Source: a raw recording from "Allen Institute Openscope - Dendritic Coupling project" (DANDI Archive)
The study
Awake head-fixed mice, free to run on a wheel, viewed Gabor-patch sequences and natural movies whose patterns were violated in later sessions. A dual-beam two-photon mesoscope imaged two depths of visual cortex at once, to ask whether coupling between apical dendrites and cell bodies depends on how well visual input matches predictions.

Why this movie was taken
One of many recordings, not chosen for its content; it may be uneventful. Male mouse 644972 (Rbp4-Cre;Camk2a-tTA;Ai93, 155 days), primary visual cortex, GCaMP6f in layer 5 pyramidal neurons (brighter when calcium rises). Left: nominal depth 20 µm, aimed at apical dendrites. Right: 295 µm, aimed at cell bodies. A bright cell can ghost at the same spot in the other panel. Blank screen 0 to 9.8 s, then regular Gabor sequences ('rotate' block: four 0.3 s images, 0.3 s blank, repeating every 1.5 s) to 50.1 s, no violations. Mean running speed 0 to 2 cm/s. Recorded at 9.5 Hz, 3 raw frames averaged per frame (160 frames, about 0.3 s each), so single images are barely resolved. Motion-corrected and denoised by the authors; fixed contrast per panel, set separately, gamma 0.7. Scale not recorded; view may be rotated or mirrored.

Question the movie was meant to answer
How does activity in the dendritic and cell-body planes behave during a blank screen and regular Gabor sequences?

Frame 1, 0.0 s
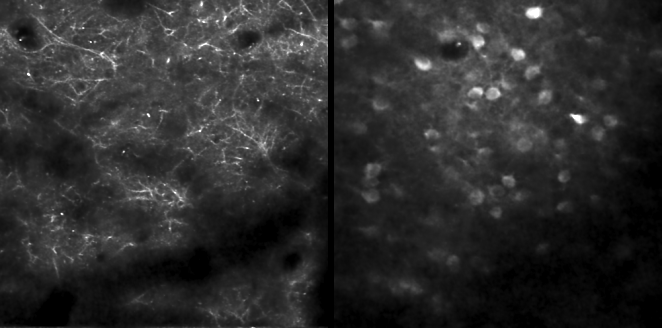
Layer 5 pyramidal neurons gather input at two sites: the soma and basal dendrites receive mostly local and feedforward drive, while the apical tuft near the pia receives much of the feedback from higher areas. In other work, tuft input strong enough to open dendritic calcium channels can turn single spikes into bursts, and back-propagating spikes can carry calcium up into the tuft. The experiment asks how closely the two compartments follow each other; this stretch, blank screen then predictable Gabors, supplies a baseline without violations.

In the superficial plane, tuft branches form overlapping sprays with bright puncta, interrupted by vessels whose unlabelled blood leaves dark gaps and a broad shadow. In the deeper plane, several dozen somata stand out from hazy neuropil, some as rings because GCaMP6f is largely kept out of the nucleus. The branches cannot be traced to particular somata here.

The mouse is facing a blank screen, so any activity now is spontaneous. A few somata far outshine their neighbours, notably an angular, evenly filled one, but one frame cannot separate raised calcium from high expression or, in that cell, probably indicator in the nucleus. Most somata are dim, consistent with sparse firing.

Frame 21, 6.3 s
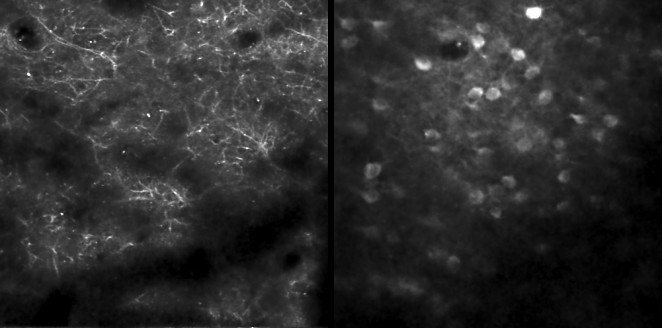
With the screen still blank, individual layer 5 neurons fire spontaneously and at different times, so their calcium rises look independent rather than like a population wave. The angular soma fades over the first two seconds and stays dim. Most of its initial brightness was therefore a decaying calcium transient, which weakens my earlier suggestion of indicator in the nucleus. A diffuse spot in the central neuropil flares near 2.2 s and is almost gone a second later, probably a short burst in a slightly out-of-focus soma or nearby dendrite. The soma at the field's edge dims, stays low for several seconds, then jumps at 6.0 s, as expected if it resumes firing. Many other bright somata hold nearly steady, so high expression or resting fluorescence probably explains much of their brightness.

The tuft has its own event early on. At 1.3 s calcium fills a branched dendrite curving around a corner vessel, with two short pieces nearby, and all have cleared by 1.9 s. Filling a whole branched stretch suggests a dendritic spike or back-propagating bursts more than a few synapses. A dim soma at the deep plane's margin flashes in the same frame and fades alongside, but one coincidence cannot show that they belong together. The larger somatic transients here have no obvious tuft match, so those spikes may not have carried detectable calcium into the tuft, or the tufts may lie outside the imaged plane.

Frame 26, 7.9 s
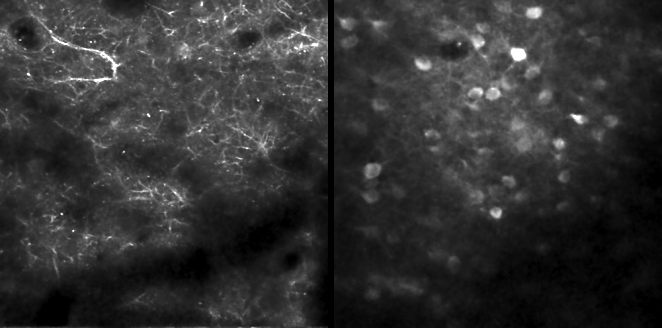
Several layer 5 neurons now become active almost together while the screen is still blank, so some internally generated event, perhaps shared input or a brief arousal shift, is probably recruiting them. Two or three somata begin to brighten by 7.6 s, and by 7.9 s at least four, scattered across the plane, are clearly up. The edge soma, which had been fading since 6.3 s, turns upward with them. My earlier picture of independent firing therefore does not hold here, although most somata stay steady, so this is a sparse subset and not a population wave.

The tufts take part too. Branches at the superficial plane's margin are already near their peak at 7.6 s, when a long bent dendrite and the process below it are only a third of the way up; by 7.9 s the bent dendrite glows along its length. It runs past the corner vessel but is a different branch from the one active at 1.3 s. Calcium filling whole branches points to regenerative dendritic spikes or back-propagating bursts more than to a few local synapses. The marginal branches rise no later than any soma seen, but no branch can be assigned to a soma, and 0.3 s frames cannot show which compartment led.

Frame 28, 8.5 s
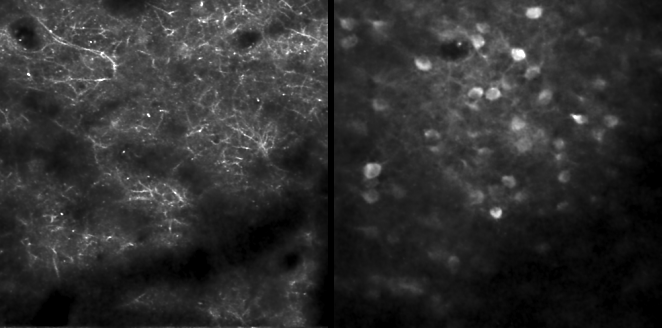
The two compartments now fall out of step: the tufts clear calcium while part of the somatic group is still active, with the screen still blank. The bent dendrite and the process below it dim by 8.2 s and are down to about a third of their peak by 8.5 s along their whole length, as the marginal branches fade too. A decay this quick suits one brief dendritic event followed by calcium extrusion and GCaMP6f unbinding, rather than a sustained plateau.

The recruited somata do not move in step. One small soma is already fading by 8.2 s, just as a blurred soma beside the central neuropil patch reaches its peak; by 8.5 s that cell is partly down too. The brightest soma stays saturated through 8.2 s, so its true peak is hidden, then drops by 8.5 s. A small lower soma holds at its maximum through 8.5 s, and a lateral soma is only now climbing. The shared input is therefore probably loose, catching cells hundreds of milliseconds apart. Dendrite and brightest soma fall together, which fits coupling but does not show that they belong to one neuron.

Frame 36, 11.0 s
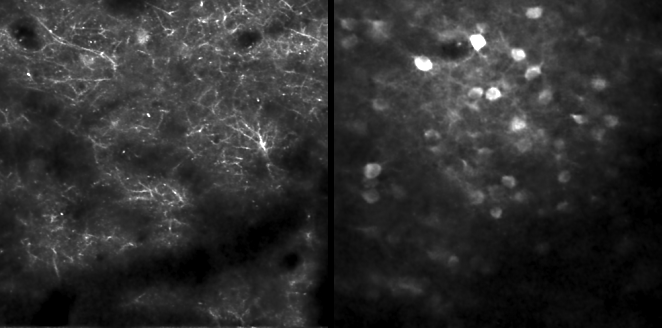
The Gabor sequence begins at 9.8 s, and over the next second several layer 5 neurons fire strongly. Their staggered timing could mean that each responds to a different image in the sequence, but a single pass cannot rule out spontaneous activity. One soma of a central pair jumps by 10.4 s, peaks at 10.7 s and is already falling at 11.0 s, when two somata flanking the vessel saturate and the blurred soma beside the central neuropil patch rises. One vessel-side neuron had also brightened modestly at 9.5 s, before the Gabors. A lateral soma that was already active from 8.8 s peaks again around stimulus onset and fades by 10.7 s, so it need not be visually driven.

Tufts are recruited in turn as well. The marginal branches of the 7.6 s event brighten again at 10.4 to 10.7 s, alongside the central-pair soma, and at 11.0 s a different dendrite lights up: calcium fills its thick stem and radiating branches, again favouring back-propagating bursts or a dendritic spike over isolated synapses. Both coincide with somatic rises, but no parent soma is identified. Two diffuse round spots in the superficial plane match the saturated somata's positions, so they are probably ghosts, not tuft activity.

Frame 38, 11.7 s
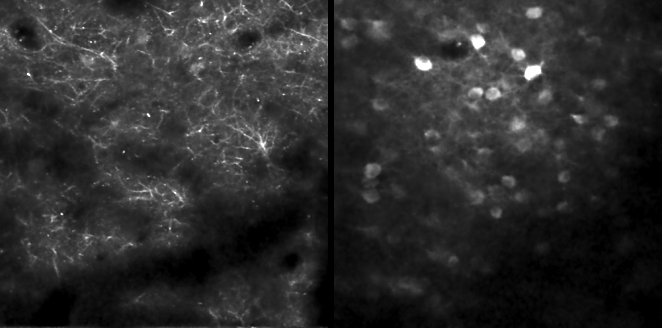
The layer 5 neurons that fired together at 11.0 s are now clearing calcium, while another joins late, so activity passes from cell to cell rather than switching on in unison. A soma with visible proximal dendrites is only partly raised at 11.0 s, saturates by 11.3 s and stays there, suggesting a strong burst. This falls near the blank and the start of the second sequence, so the last Gabor, its offset, the next image or spontaneous firing could each explain it.

The blurred central soma peaks at 11.3 s and is down by 11.7 s; the two vessel-side somata start to drop from saturation, one showing its darker nucleus again.

The thick tuft dendrite holds through 11.3 s, then dims along stem and branches while the late soma stays saturated. That makes this soma a less likely parent, although thin dendrites can clear calcium faster than somata. A new diffuse superficial spot matches the late soma's position, so it is probably its ghost.

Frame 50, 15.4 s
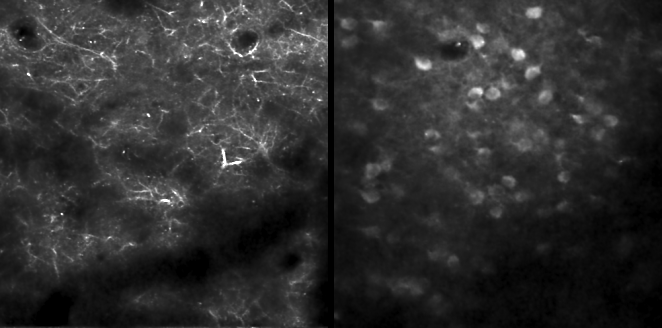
Layer 5 tufts now become strongly active without a matching somatic burst, the clearest mismatch between the planes so far. At 14.8 s these branches are inconspicuous; by 15.4 s, late in the fourth sequence, calcium fills a thick forked dendrite, a process curving around a vessel, nearby branches and a short segment within the lower bundle. They may be separate stretches of one tuft crossing the plane or several tufts recruited together. No soma brightens comparably. In other V1 recordings almost every tuft event is also seen in its soma, while about 40% of somatic events fail to reach the tuft [PMC6974354], so the parents probably lie outside the somatic plane; a local dendritic spike with little somatic firing is the less likely alternative.

Before this, the somata were mostly recovering. The late-firing neuron drops by 12.3 s, then fades slowly until its darker nucleus shows. The earlier tuft dendrite clears sooner, by about 12.3 s. The strong first-sequence responses do not visibly recur with later Gabors, which weakens image-locked drive as their explanation, although adaptation could contribute.

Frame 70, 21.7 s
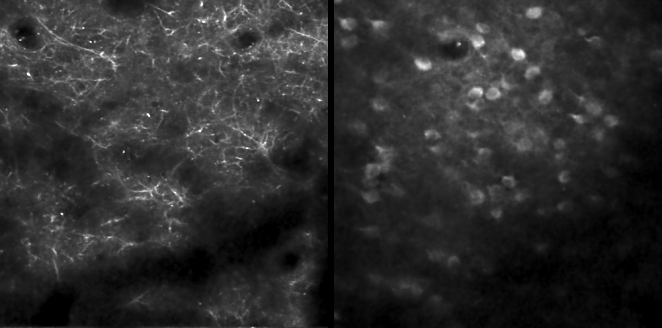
Layer 5 neurons keep taking turns, and for the first time a tuft and a soma rise together twice. The dendrites active at 15.4 s clear in two steps: the forked branch and the lower-bundle segment peak first and have largely dimmed by 16.1 to 16.4 s, while the process around the vessel and a small fork below it peak near 15.8 to 16.1 s and fade by about 17 s. This favours at least two separately recruited tufts, though differences in branch thickness or local calcium clearance could also explain it.

From 18.0 s another thick dendrite beside that vessel, with long processes below it, fills as a blurred lateral soma starts to rise. Both are high at 18.6 s, dip by 19.5 s, climb again at 19.9 to 20.2 s and then decay, the soma more slowly. Two matched rises make them the best candidates so far for one neuron, although shared input would look similar and no trunk connects them in view.

Other somata burst without a comparable tuft event, including one with a short process at 16.7 s and one in the deep plane's corner at 19.9 s. An irregular cell or dendrite beside a dim soma pair rises at 21.4 to 21.7 s. Because different structures respond with each repeat, strong locking to the sequence is not apparent.

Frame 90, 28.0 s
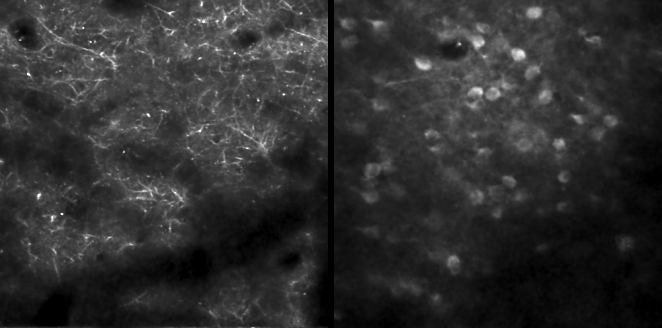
Layer 5 neurons again fire in a small, loosely timed group. A ring-shaped soma below the central neuropil and the branch along the broad vessel shadow peak together at 22.1 to 22.4 s and are already falling at 22.7 s, while the lateral soma with a short process saturates at 22.4 to 22.7 s. That soma also burst at 16.7 s and recovers by about 24 s, consistent with a brief burst.

A fan-shaped dendrite behaves separately. It brightens at 22.4 to 22.7 s, dims by 23.3 s, then refills more strongly at 24.3 s together with a short segment further out, and fades over the next second. No soma rises with the second filling, so its parent is probably out of plane. The same branches and outer segment had risen weakly together at 9.1 s; those lit at 11.0 s were different ones at the same junction, so dendrites of two neurons may cross there.

A soma beside the central neuropil brightens at 24.9 s, is dim at 25.8 and 27.1 s, and rises again at 28.0 s. Both rises fall near the start of a sequence, a weak hint of stimulus locking that chance could equally produce. Two deeper somata join at 28.0 s, while small superficial puncta brighten without filling a tuft, perhaps local dendritic calcium or branches crossing the plane. A thin line crosses the deep plane; no superficial branch lights up over it, so it is probably a deep process, not a ghost.

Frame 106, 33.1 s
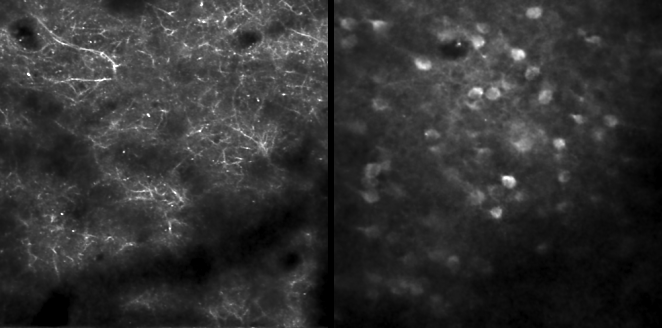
Layer 5 neurons continue to fire in small, changing groups, but some members now reappear together. The lateral soma with a short process bursts again at 28.4 to 28.7 s, as the thin deep line flares; nothing superficial brightens over it, which supports a real deep process. A blurred cell beside another lateral soma peaks at 30.3 s. At 30.9 s the forked dendrite and lower-bundle segment of 15.4 s refill together, this time without the process around the vessel. The first two therefore probably share a tuft, and the vessel process belongs to another. Again no soma rises comparably with them at onset.

By 31.5 s the soma within the central neuropil bursts as a set of mid-field tuft branches peaks; the branches are nearly quiet by 32.1 s while the soma is still fading. A short dendritic segment fills at 32.1 s, and the ring-shaped lower soma saturates from 32.5 s.

At 33.1 s that soma is already falling as the long bent dendrite of the 7.9 s event fills again, with the process below it. The soma beside the neuropil and a small lower soma rise with it, and both also rose at 7.9 s. This repeat suggests coupling without proving parentage, because the soma beside the neuropil also rose at 24.9 and 28.0 s without the dendrite. Its rises at 31.5 and 33.1 s come well into sequences, weakening my stimulus-locking hint.

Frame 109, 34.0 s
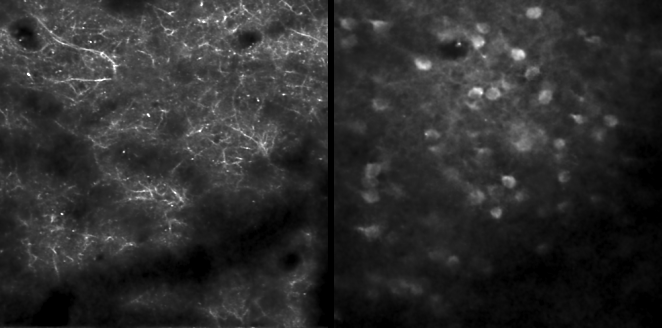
Layer 5 neurons are clearing calcium after the joint event at 33.1 s, but the compartments fall out of step. The bent dendrite and the process below it brighten further at 33.4 s, then dim together along their length by 33.7 and 34.0 s. Their shared rise and fall, here as at 7.9 s, supports one branch system, or two dendrites recruited together.

The brighter lower soma was already past its peak at 33.1 s, so it is a poor match for the dendrite. The soma beside the neuropil starts to fade at 33.4 s but is still well raised, and the small lower soma peaks with the dendrite at 33.4 s before fading. Both of these also joined the dendrite at 7.9 s, where the small lower soma stayed up longer than the dendrite did. They are the better-timed candidates, but a shared input reaching several neurons would look the same, and a parent outside the plane remains possible.

A cell with a short process near the deep plane's edge brightens at 34.0 s, just after a new sequence starts. A response to its first image, a late response to the preceding one or spontaneous firing would all fit.

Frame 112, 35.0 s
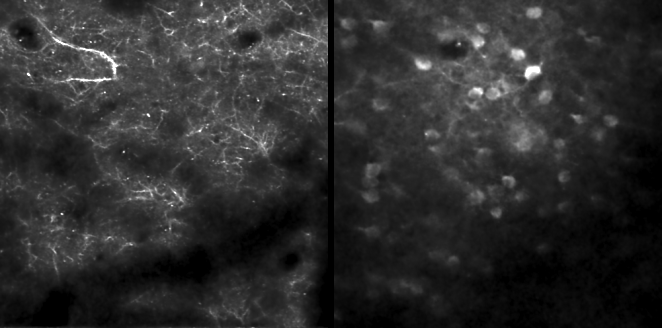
The bent dendrite beside the vessel is recruited again less than two seconds after its last event, this time with a different soma. It is still clearing at 34.4 s, brightens strongly by 34.7 s and saturates at 35.0 s. The process below again brightens with it through the sharp bend, strengthening the case for one branch system.

A dim, ring-like soma rises slightly at 34.7 s, then saturates at 35.0 s while thin processes appear around it, converging on the cell body. This suggests a burst whose calcium reaches its basal dendrites. It is the same neuron that saturated at 11.3 s, when the bent dendrite stayed quiet, so a strong burst in this cell does not require the dendrite and the pairing is weak. The dendrite's earlier rise could mean tuft input came first, but thin branches also raise calcium faster than somata. The small lower soma and the soma beside the neuropil, which joined the dendrite at 33.1 s, do not rise this time, so neither pairing is exclusive either.

Both rises fall late in a sequence, so the last images could contribute. The edge cell is quiet by 34.7 s, consistent with a brief burst.

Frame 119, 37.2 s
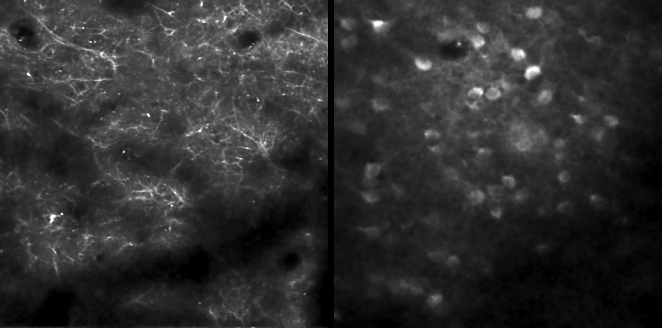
The bursting layer 5 neuron now separates into fast and slow calcium compartments. Its thin processes, probably basal dendrites, are clearest at 35.3 s and largely gone by 35.9 s, while its soma stays saturated through 35.9 s and then fades slowly enough for a darker nucleus to reappear. Thin dendrites have more membrane per volume for extrusion, which probably explains the difference. The long superficial dendrite is already dimming at 35.3 s, when the basal processes peak, so the two remain about a frame apart and parentage stays open. My 11.7 s argument against a parent because it outlasted its dendrite is therefore weak. The diffuse superficial spot at 35.3 to 35.9 s is probably this soma's ghost.

Activity then moves on. An angular soma near the field's edge saturates by 36.6 s and is fading by 37.2 s, with no obvious tuft partner. At 37.2 s a short superficial dendritic segment flares as a deep soma far from the earlier burst brightens; their positions do not match, so ghosting is unlikely, but their synchrony could be chance.

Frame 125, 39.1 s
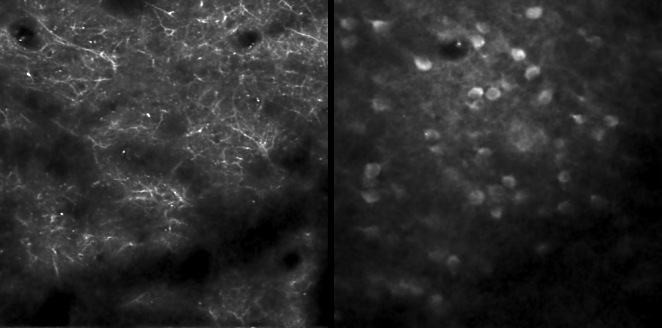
The layer 5 network settles into a quiet spell after one more brief, small event. The short dendritic segment and the distant deep soma that flared at 37.2 s stay up together at 37.5 s, when both peak. Both fall by 37.8 s and are close to baseline by 38.4 s. The pair also rose weakly together at 28.0 s, so chance synchrony is less likely than I suggested and one neuron becomes a reasonable guess, although shared input to two neurons could look the same. The soma also rose weakly at 18.3 s without the segment, as expected if smaller bursts fail to reach the tuft. Calcium stays confined to the short segment, which suggests a branch that only briefly crosses the plane, or a local dendritic event.

Elsewhere, calcium is mainly being cleared. The angular edge soma keeps fading, and the neuron that burst at 35.0 s declines over the whole interval as its darker nucleus becomes clearer. A new sequence starts near 38.3 s, yet no soma or tuft clearly joins by 39.1 s. This again argues against strong locking to sequence onset, at least among the neurons visible here.

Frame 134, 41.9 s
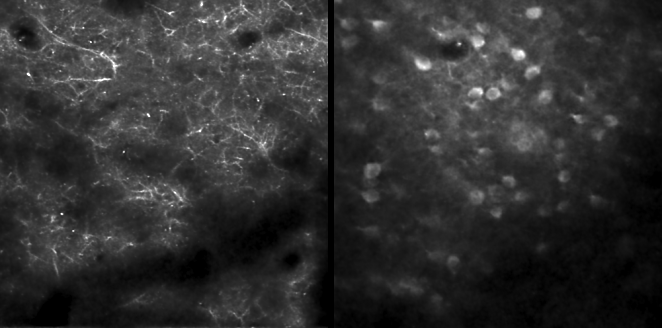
The quiet spell ends as layer 5 neurons resume brief, separate events, and the long bent tuft dendrite is recruited again. The angular edge soma rises from 39.4 s and peaks at 39.7 s, before the next Gabor sequence, then declines, so a fresh burst interrupts its recovery. At 40.0 to 40.3 s a short superficial segment beyond the vessel shadow flares just as another soma at the deep plane's margin brightens; both are down by 41.0 s. Their positions do not match, so ghosting is unlikely, but shared input could link different neurons.

At 41.9 s calcium fills the bent dendrite and the process below it, their fourth clear joint rise after 7.9, 33.4 and 35.0 s, which supports one branch system. Two deep processes brighten in the same frame, one beside the vessel and a thin one below it. The thin one overlies the bend, but it was absent at 33.4 and 35.0 s when the superficial branch was brighter, so it is probably a real deep dendrite rather than a ghost. Both could belong to neurons recruited with the bent dendrite. No soma has yet risen comparably, so its parent remains unresolved.

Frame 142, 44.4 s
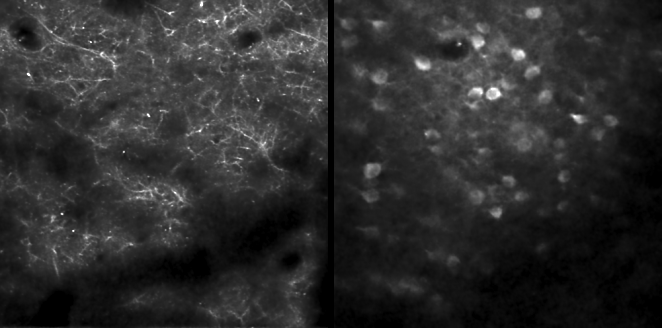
Layer 5 neurons again pass activity along rather than firing together. Calcium in the bent tuft dendrite peaks at 42.2 s and is mostly cleared by 42.9 s, consistent with a brief event. The two deep processes that lit with it fade on nearly the same schedule, so they could share that event, but no soma shows a comparable rise by 42.2 s, and the dendrite's parent may lie outside the plane.

A lateral angular soma and a ring-like soma across the field rise at 42.5 s, while the dendrite is already falling, which makes them poor candidates for its parent. They rise in the blank just before the sequence at 42.8 s, so that sequence cannot have started them. A small lower soma follows at 43.8 s. All three were also active around 7.6 to 9 s, when the bent dendrite filled, so a loosely timed ensemble may be recurring.

One soma of the central pair, unchanged at 43.5 s, saturates by 44.1 s and is falling at 44.4 s as its darker nucleus returns. A dim soma to one side rises with it. Small processes near the superficial plane's margin flash at 44.1 s, but no large mid-field tuft fills, so strong somatic firing again need not produce visible calcium across the superficial plane.

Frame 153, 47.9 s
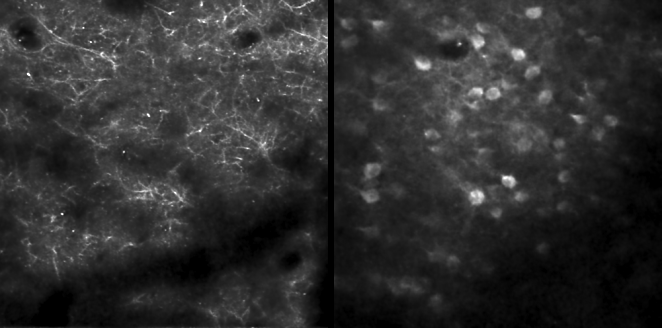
Layer 5 neurons spend about three seconds mostly clearing calcium, then a new small group fires almost together. The central-pair soma that burst at 44.1 s falls quickly by 45.1 s and then settles with its darker nucleus visible. One lateral soma flares at 44.8 s and is near baseline by 45.7 s, consistent with a short spike burst.

Two neighbouring lower somata are still dim at 47.3 s but very bright by 47.9 s, as a diffuse patch in the neuropil (probably an out-of-focus soma or dendrite) and a small branched process to one side also rise. Shared local input could recruit them together. The sequence starting near 47.3 s could contribute, but the two preceding sequences evoke no such joint rise, so the Gabors alone are not a sufficient trigger.

Tuft branches at the superficial field's margin brighten by 47.9 s, but no large mid-field tuft fills. Their link to these somata remains unknown, and compartmental coupling still looks selective or is only partly sampled.

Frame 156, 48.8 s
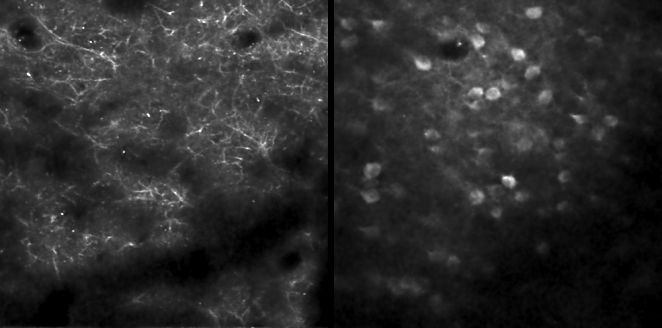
The neurons that fired together at 47.9 s quickly fall out of step, so they probably shared a trigger but not the same spike train. The lower of the two neighbouring somata stays bright through 48.2 s, drops sharply by 48.5 s and is close to its earlier dim state by 48.8 s. A blurred streak running from it fades with it and may be one of its dendrites just out of focus. Its neighbour keeps rising to saturation at 48.2 s and is still well raised at 48.8 s, which suggests more or later spikes, though slower calcium clearance could also contribute.

The diffuse neuropil patch and the branched lateral process fade as well, consistent with brief activity. One central-pair soma brightens only at 48.5 s, late in the sequence, perhaps a few spikes. The marginal tuft branches peak at 48.2 s and are down by 48.5 s, following the lower soma rather than its neighbour. That makes them possible partners, but from a single event and with only the margin of that tuft in view; no large mid-field tuft fills.

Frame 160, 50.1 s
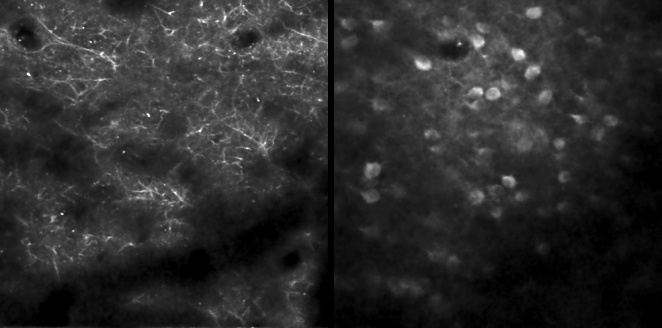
Layer 5 neurons end the recording as they have behaved throughout, with a few cells firing briefly in turn while the rest recover. The upper of the two neighbouring lower somata, still raised at 48.8 s, falls quickly by 49.2 s and then slowly, consistent with its burst being over. The small soma beside the central neuropil jumps at 49.5 s and is already fading at 49.8 s. The neuron that burst at 35.0 s jumps only at 49.8 s and has begun to dim by 50.1 s.

These rises fall near the third and fourth images of the final sequence, so different image preferences could explain the stagger, but most earlier repeats showed no matching pattern. The bent tuft dendrite refills weakly at 49.5 to 49.8 s, to about a third of its 33.4 s level, as the soma beside the neuropil fires. The two also rose together at 7.9 and 33.1 s, but the dendrite filled without this soma at 35.0 and 42.2 s and the soma rose without the dendrite at 24.9 and 28.0 s. They may therefore share input rather than belong to one neuron, or neighbouring dendrites may run together there.

In this stretch, blank and Gabors alike bring sparse, shifting activity; coupling between planes remains intermittent, with a few repeated pairings but no soma–tuft pair traced anatomically.

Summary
Layer 5 pyramidal neurons combine local and feedforward input near the soma with largely feedback input in the apical tuft. Back-propagating spikes and dendritic spikes can link the two compartments. Here GCaMP6f reports sparse, shifting activity in both. During the blank screen, single somata fired at different times and a dendrite around a corner vessel filled at 1.3 s. From 7.6 s several somata, marginal tuft branches and a long bent dendrite became active nearly together; the dendrite cleared within about a second while some somata stayed up. After the Gabors began at 9.8 s, strong staggered somatic bursts and further tufts appeared at 10.4–11.7 s, but did not visibly recur with later sequences. Tufts filled without a matching soma at 15.4, 24.3 and 30.9 s; the forked dendrite and lower-bundle segment of 15.4 s filled together again at 30.9 s. One tuft and a lateral soma rose together twice, near 18.6 and 20.2 s. The bent dendrite filled at 7.9, 33.4, 35.0 and 42.2 s, and weakly at 49.5 s. Somata burst without a large mid-field tuft at 44.1 and 47.9–48.2 s. Most transients decayed within one to a few seconds, and many somata stayed nearly steady throughout.

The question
The movie answers partly. Both planes show sparse, brief, changing activity during blank and Gabors alike: among 45 active structures followed, new rises came at about 1.9 per second before the Gabors and 2.0 during them, without significant clustering in the 1.5 s cycle. Events in the two planes sometimes coincide (7.9, 11.0, 18.6, 33.1 s), but tufts also fill without a comparable somatic burst and somata burst without a large tuft event. Other V1 work found that nearly all tuft events appear in the soma while about 40% of somatic events fail to reach the tuft, with or without visual stimulation [PMC6974354]; unmatched tufts here therefore probably have parents outside the plane. Coupling within neurons is not resolved: no tuft is traced to a soma, bright somata ghost into the superficial panel, and 0.3 s frames hide who leads. The blank is too short for a firm rate comparison, and subtle image tuning would need trial averaging.

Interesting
1. The bent dendrite fills repeatedly with different somatic company: several somata at 7.9 s, two of them again at 33.1 s, a ring-like soma at 35.0 s, no comparable soma at 41.9 s. The ring-like soma had burst at 11.3 s without the dendrite. One neuron with an unseen parent may join changing ensembles, or two dendrites may run side by side. Repetition is clear; the explanation is uncertain. Tracing it through a volume stack, then imaging its soma and tuft together, would test this.

2. Some tuft–soma pairs repeat. A short superficial segment and a distant soma rise together at 37.2–37.8 s and weakly at 28.0 s, and the same pair flared together in a recording of this mouse a day earlier. A larger tuft and a lateral soma share two rises near 18.6 and 20.2 s. Each may be one neuron crossing both planes; confidence is moderate, since shared input could mimic it. Many more events, or filling single cells, would test it.

3. A blank-screen event spans both planes at 7.6–8.5 s, across scattered cells, and three of its somata are active in close succession again at 42.5–43.8 s, just after the bent dendrite. The coincidence is clear; a recurring ensemble or brief arousal event is a guess. Pupil, whisker and wheel traces aligned to many such events, against time-shuffled controls, would test it.

